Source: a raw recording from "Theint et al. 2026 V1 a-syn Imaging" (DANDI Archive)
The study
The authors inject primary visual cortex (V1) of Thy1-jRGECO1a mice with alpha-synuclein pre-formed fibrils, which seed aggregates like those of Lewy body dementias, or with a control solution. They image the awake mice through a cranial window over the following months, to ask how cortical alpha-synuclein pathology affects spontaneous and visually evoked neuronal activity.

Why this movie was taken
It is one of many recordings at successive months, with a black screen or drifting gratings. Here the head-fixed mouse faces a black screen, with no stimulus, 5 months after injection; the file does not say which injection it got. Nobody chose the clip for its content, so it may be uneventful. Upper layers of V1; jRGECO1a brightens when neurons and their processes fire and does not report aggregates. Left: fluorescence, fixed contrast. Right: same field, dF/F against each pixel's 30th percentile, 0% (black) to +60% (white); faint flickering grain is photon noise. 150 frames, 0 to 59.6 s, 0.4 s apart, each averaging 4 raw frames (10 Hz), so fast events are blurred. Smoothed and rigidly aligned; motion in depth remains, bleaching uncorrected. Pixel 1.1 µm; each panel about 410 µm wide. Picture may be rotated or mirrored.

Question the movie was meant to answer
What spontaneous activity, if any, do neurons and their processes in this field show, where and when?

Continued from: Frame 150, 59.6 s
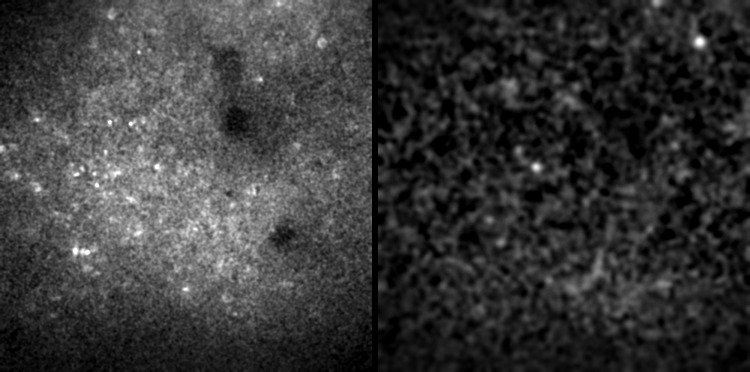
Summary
This field in upper V1, probably layer 2/3, combines neuropil, whose jRGECO1a brightens when spikes or synaptic input admit calcium, with small cell bodies. For a minute in front of a black screen, activity was sparse but recurrent. Compact profiles, mostly about 7–12 µm across, brightened by 40–130% for one to several frames. The largest fired beyond the large vessel at 2.4–3.6 s. Others fired repeatedly: far beyond that vessel at 11.6, 34.8 and 48.8–50.4 s, at the end of the upper row of puncta at 12.0, 25.6 and 34.8 s, between cluster and smaller vessel at 17.2, 19.6, 40.8–42.8, 49.2 and 52.8 s, between cluster and large vessel at 20.4, 39.2–42.0, 56.0 and 59.6 s, and about 100 µm from the row at 16.4, 47.6, 50.0 and 52.4 s. Loose groups fired at 14.8, 17.2–17.6, 41.2–42.0, 49.2 and 52.4–52.8 s. Neuropil fluctuated by about ±10%, lowest near 23.2, 31.6 and 36.0 s and highest at 41.2 and 50.0 s. Bright, inert puncta did not follow these swings, so real calcium changes are more likely than movement. A clear displacement, at 57.2 s, dimmed the puncta but hardly changed the neuropil.

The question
Largely yes. Individual neurons fire briefly and repeatedly on both sides of the vessels. The best evidence is graded decay: the flares at 2.4, 25.6, 30.8 and 50.0 s fade over the following frames. Single-frame flares are also plausible, because in Thy1-jRGECO1a mice the signal halves in 0.11–0.18 s (PMC6181368). Sudden brightenings outnumber sudden dimmings about thirty to one, which refocusing would not produce. More sites are active when neuropil is bright (correlation about 0.5, beyond chance), and sites coincide more than independent firing predicts. This fits weak shared drive; in V1, neuropil fluctuations are coherent over at least 200 µm (PMC5519560). The cause of that drive is not recorded, and the clip cannot link activity to alpha-synuclein.

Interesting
1. Much of the upper row and many cluster puncta stay bright without flaring (0.0 to 59.6 s). They are probably jRGECO1a in lysosomes, which collects there and does not respond (PMC4846379), or lipofuscin; the end of the row does fire. Moderately sure. Test: emission spectra and lifetime in vivo, then LAMP1 and phospho-synuclein staining, in fibril and control mice.

2. What looks like a row of boutons beyond the large vessel at 41.2–42.0 s is probably neighbouring cell bodies: its members brighten independently, and one is a ring with a dark centre that lights again at 59.6 s. Fairly sure for the ring, less for the others. Test: a nuclear marker with a z-stack of the same field.

3. The same neurons recur in groups: sites active at 17.2–17.6 s return together at 52.4–52.8 s. This could be a small assembly sharing input, or chance among few, often active cells. Low confidence. Test: recordings of many minutes with running and pupil size, asking whether the groups recur beyond chance and with arousal.

